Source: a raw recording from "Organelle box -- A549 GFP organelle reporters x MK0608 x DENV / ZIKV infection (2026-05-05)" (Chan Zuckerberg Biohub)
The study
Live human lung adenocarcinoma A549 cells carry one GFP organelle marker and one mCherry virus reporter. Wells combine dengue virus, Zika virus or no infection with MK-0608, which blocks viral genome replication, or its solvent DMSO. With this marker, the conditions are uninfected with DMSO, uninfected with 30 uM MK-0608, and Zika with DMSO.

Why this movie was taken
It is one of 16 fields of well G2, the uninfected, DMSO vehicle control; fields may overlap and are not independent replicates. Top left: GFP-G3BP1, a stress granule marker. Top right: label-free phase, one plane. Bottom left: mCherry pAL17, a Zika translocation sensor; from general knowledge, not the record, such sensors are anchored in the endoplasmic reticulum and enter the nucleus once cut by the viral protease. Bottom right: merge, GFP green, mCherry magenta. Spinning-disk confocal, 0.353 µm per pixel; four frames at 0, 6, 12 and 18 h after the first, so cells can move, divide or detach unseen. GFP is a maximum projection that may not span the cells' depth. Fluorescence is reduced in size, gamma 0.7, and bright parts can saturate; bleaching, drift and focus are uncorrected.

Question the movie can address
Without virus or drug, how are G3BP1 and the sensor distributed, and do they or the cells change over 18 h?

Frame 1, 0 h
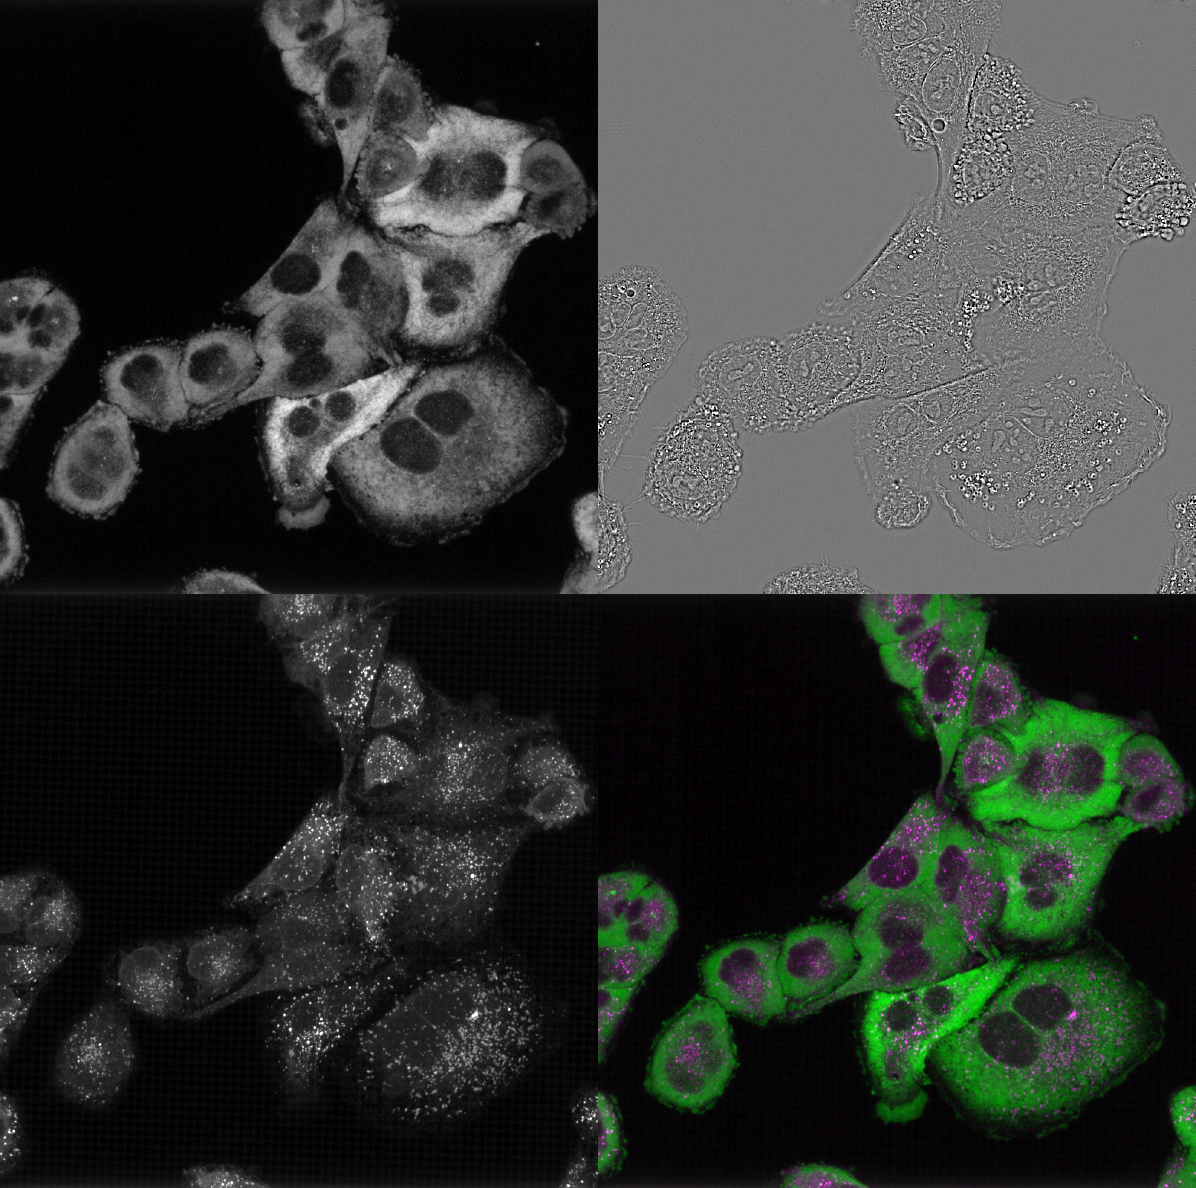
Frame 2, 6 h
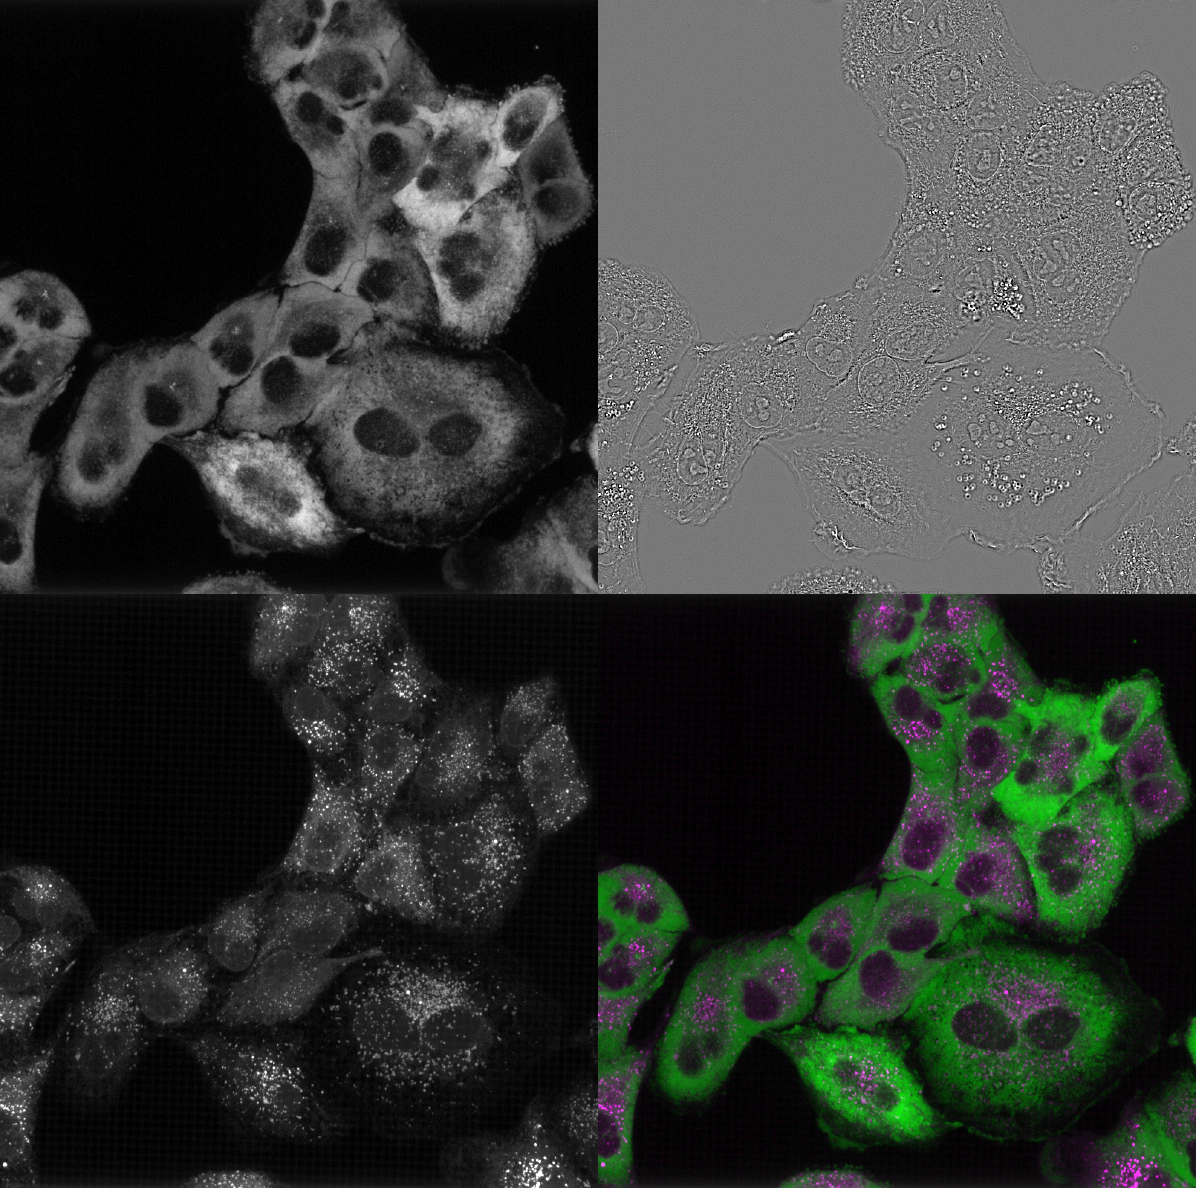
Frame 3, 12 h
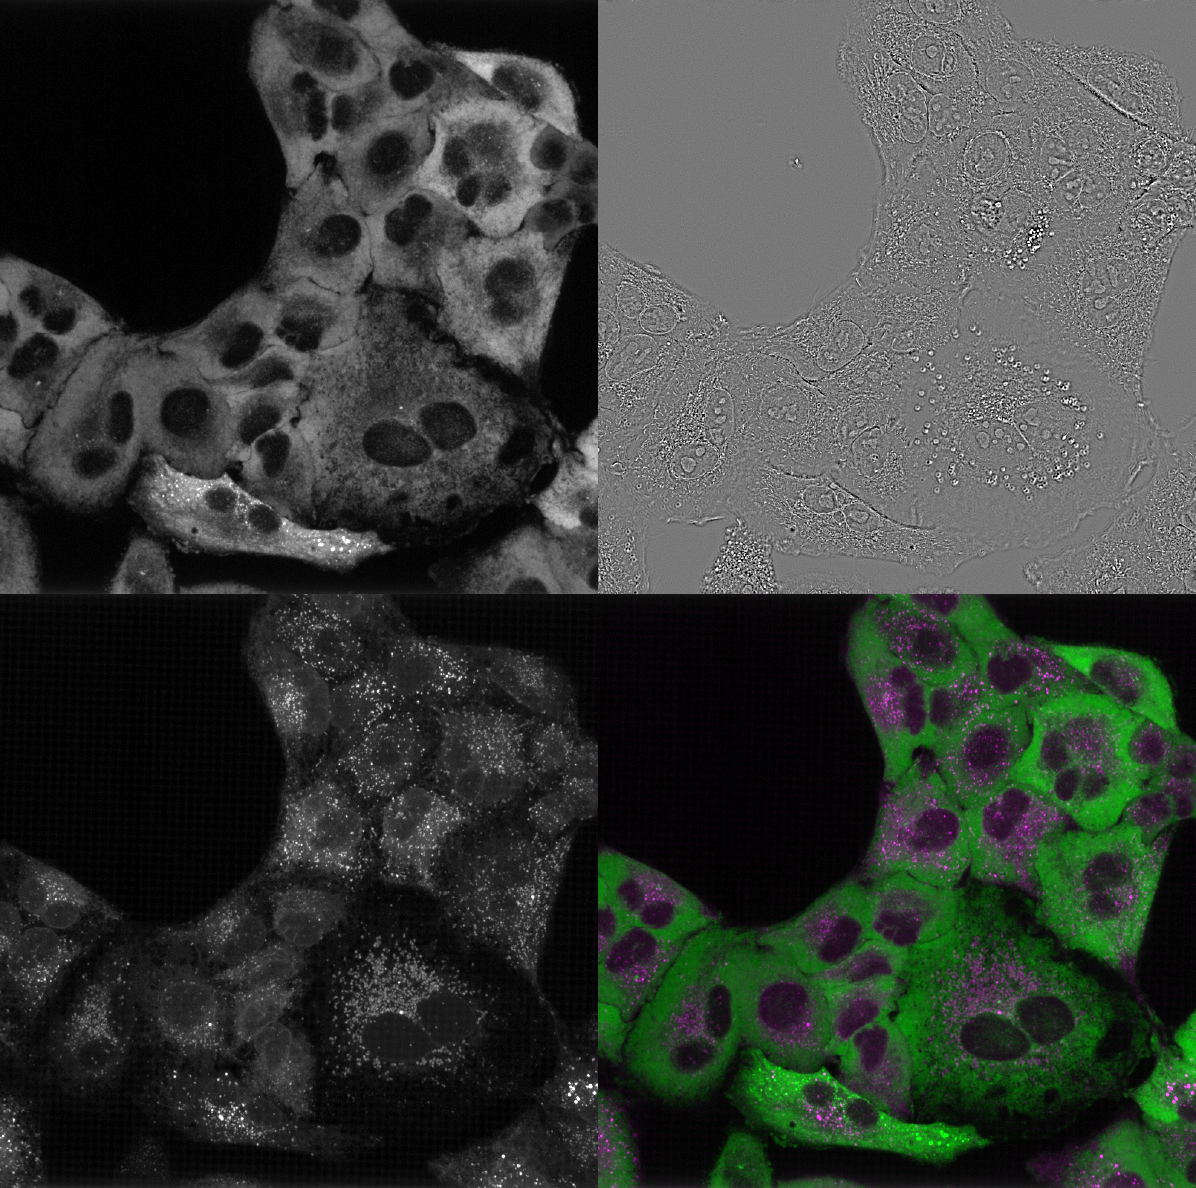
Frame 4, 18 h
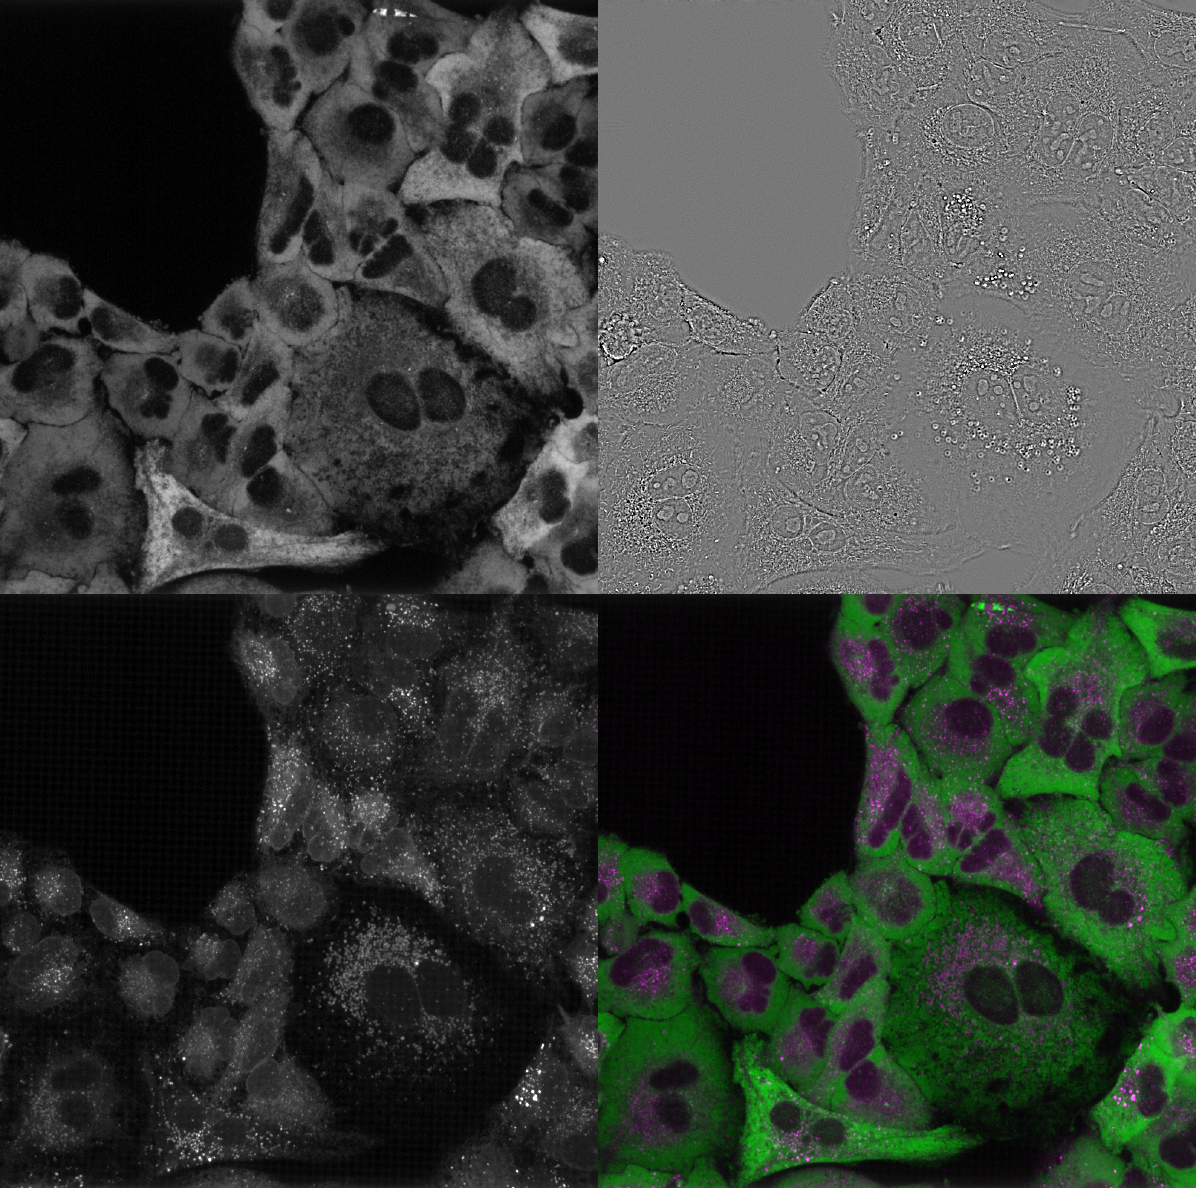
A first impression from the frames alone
One uninfected, drug-free cell condenses G3BP1 into a field of foci and disperses it again. The cell has mottled GFP without distinct bright foci at 6 h, many bright G3BP1 foci at 12 h, and none at 18 h, when it is still bright, spread and binucleate. Neighbours never show a comparable field of foci. G3BP1 condensation on RNA released by stalled translation is established. Because the cell was at least as bright earlier without foci, high expression alone does not explain the timing. A private, passing stress acting on a G3BP1-rich cell is my inference. Candidate triggers are its strong elongation, its binucleate state or a phase of the cell cycle. The cell's identity across six-hour gaps is likely but not proven.

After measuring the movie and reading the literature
One unstressed cell shows G3BP1 spots once
In a dish with no virus and no drug, one cell with two nuclei showed about 25 bright spots of the stress protein G3BP1 at one time point and only 2 to 4 at each of the other three; no matching cluster appeared in four other uninfected movies, and the cause is untested.

What could not be tested comes first: nothing in this movie reports RNA, initiation factors or translation, so calling these foci stress granules, and naming a stress, is inference.

What is seen is one cell in one frame. G3BP1 is the main scaffold of stress granules, droplets of RNA and protein that gather when translation initiation stalls. In this uninfected, drug-free field a bright binucleate A549 cell has 3, 4, 25 and 2 bright foci at 0, 6, 12 and 18 h, while its median GFP stays near steady. The strongest stand up to 4.7 times above local GFP although some pixels saturate. They do not follow the mCherry sensor.

Across 20 uninfected frames in five fields, this is the only one with more than three strong foci within 35 pixels; it has nine. The Zika field goes from 2 to 16. The margin depends on threshold, being 10 against 6 at a looser one, and whole-frame totals do not separate: another uninfected frame has 20 strong foci against 25 here, only scattered. So the cluster, not the presence of foci, is unusual. Fields may overlap, individual cells were not counted, and the cell was picked because it stood out.

Could the projection have made it? A maximum projection can add debris lying above a cell, though none is evident in the one phase plane. It can also miss foci outside its depth, so absence at 6 and 18 h is less secure than presence at 12 h; at 6 h the cell looks thicker. Whole-field sharpness falls smoothly (0.0175, 0.0152, 0.0144, 0.0137), so focus did not single out 12 h. Size reduction and gamma blur and compress small foci rather than create them. Four frames cannot show duration or identity with certainty: foci lasted anything under 12 h.

Stray infection is unlikely: the sensor is not clearly nuclear. That contrast is visual in Zika, and one early Zika cell has foci with little nuclear sensor.

The first reader's private passing stress is possible. Timing argues against expression alone, since GFP was no lower before, but abundant G3BP1 is a published driver, and a fluctuation near threshold would look the same. Elongation and two nuclei are seen at 18 h without foci.

The nearest paper opened shows short-lived G3BP1 foci in uninfected cells exposed to signals from infected ones. What is left is a single example with no added inducer. Its use is as a caution: one granule-bearing cell does not by itself signal infection.

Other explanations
1. Clustering of the overexpressed GFP fusion without a translation stall, about 17%. For: bright cell; overexpressed G3BP1 can form granules. Against: GFP slightly higher at 0 and 6 h without foci. No test here separates it from the favoured reading.
2. Green-only bodies (autofluorescence, debris above or in the cell), about 13%. For: sizes vary, some irregular, larger near the tip. Against: no match to mCherry puncta, nothing evident in one-plane phase, nearly gone at 18 h. Not excluded.
3. A different cell, or foci outside the projected depth at 6 or 18 h, about 6%. For: six-hour gaps; the cell looks thicker and its nuclei less distinct at 6 h. Against: same place, two nuclei, similar brightness; 12 and 18 h shapes agree. The 0 to 6 h link is weakest.
4. Stray Zika or a paracrine signal, about 3%. Against: uninfected well; sensor not clearly nuclear (nuclei 0.063, 0.049; cytoplasm 0.047, 0.054 at 12 h; about equal at 18 h); foci gone by 18 h. Weak points: whole-field red percentiles did not separate this movie from Zika, so the contrast rests on visibly filled Zika nuclei; one Zika cell at 6 h has foci with little nuclear sensor.
5. Focus, saturation or display artefact creating the foci, under 1%.

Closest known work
NEAREST, PMC8976915 (opened, passages): GFP-G3BP1 foci in uninfected cells near infected ones or given virus-free supernatant; gone within 20 min of removal, against up to 3 h for arsenite granules. Same: short-lived G3BP1 foci in uninfected cells. Differs: a known inducer. Left as new: only one A549 example with no added inducer, cause unknown.
PMC6399301 (opened, passages): slight rise of basal granules on Bmal1 silencing in a GFP-G3BP1 line. Same: granules without added stress. Differs: population measure; the passages read show no rise and fall in one untreated cell.
PMC6826007 (opened, passages): says overexpressed G3BP1 could induce granules. Differs: zebrafish knock-in, heat.
PMC13036192 (opened, passages): review; G3BP1 overexpression alone can drive assembly.
PMC12978184 (opened, passages): A549 G3BP1-GFP knock-in, granules after TMTD and recovery. Differs: chemical stress; I found no untreated-cell rate in the passages read.
PMC6613768 (opened, passages): about 10% of Zika-infected Huh7 cells with TIA-1 granules. Differs: infected, fixed.
PMC9388085 (abstract only): dsRNA can activate PKR and granules, a possible private trigger.
Oscillating granules in hepatitis C infected cells are recalled from memory; searches did not surface that paper.

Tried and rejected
Difference and Laplacian spot counts counted mottle and edges; replaced by the ring test. The change of detector came after seeing the first fail, though it was checked on the Zika movie. Bleed-through, saturation and focus tested and not supported; stray infection unlikely but only visually contrasted. Field red percentiles failed as an infection test. Bright-area density is weak in Zika. The 'components' count in a check includes mottle and was dropped. A last search was refused, quota spent. Cell-cycle phase and per-cell matched expression were not tested.

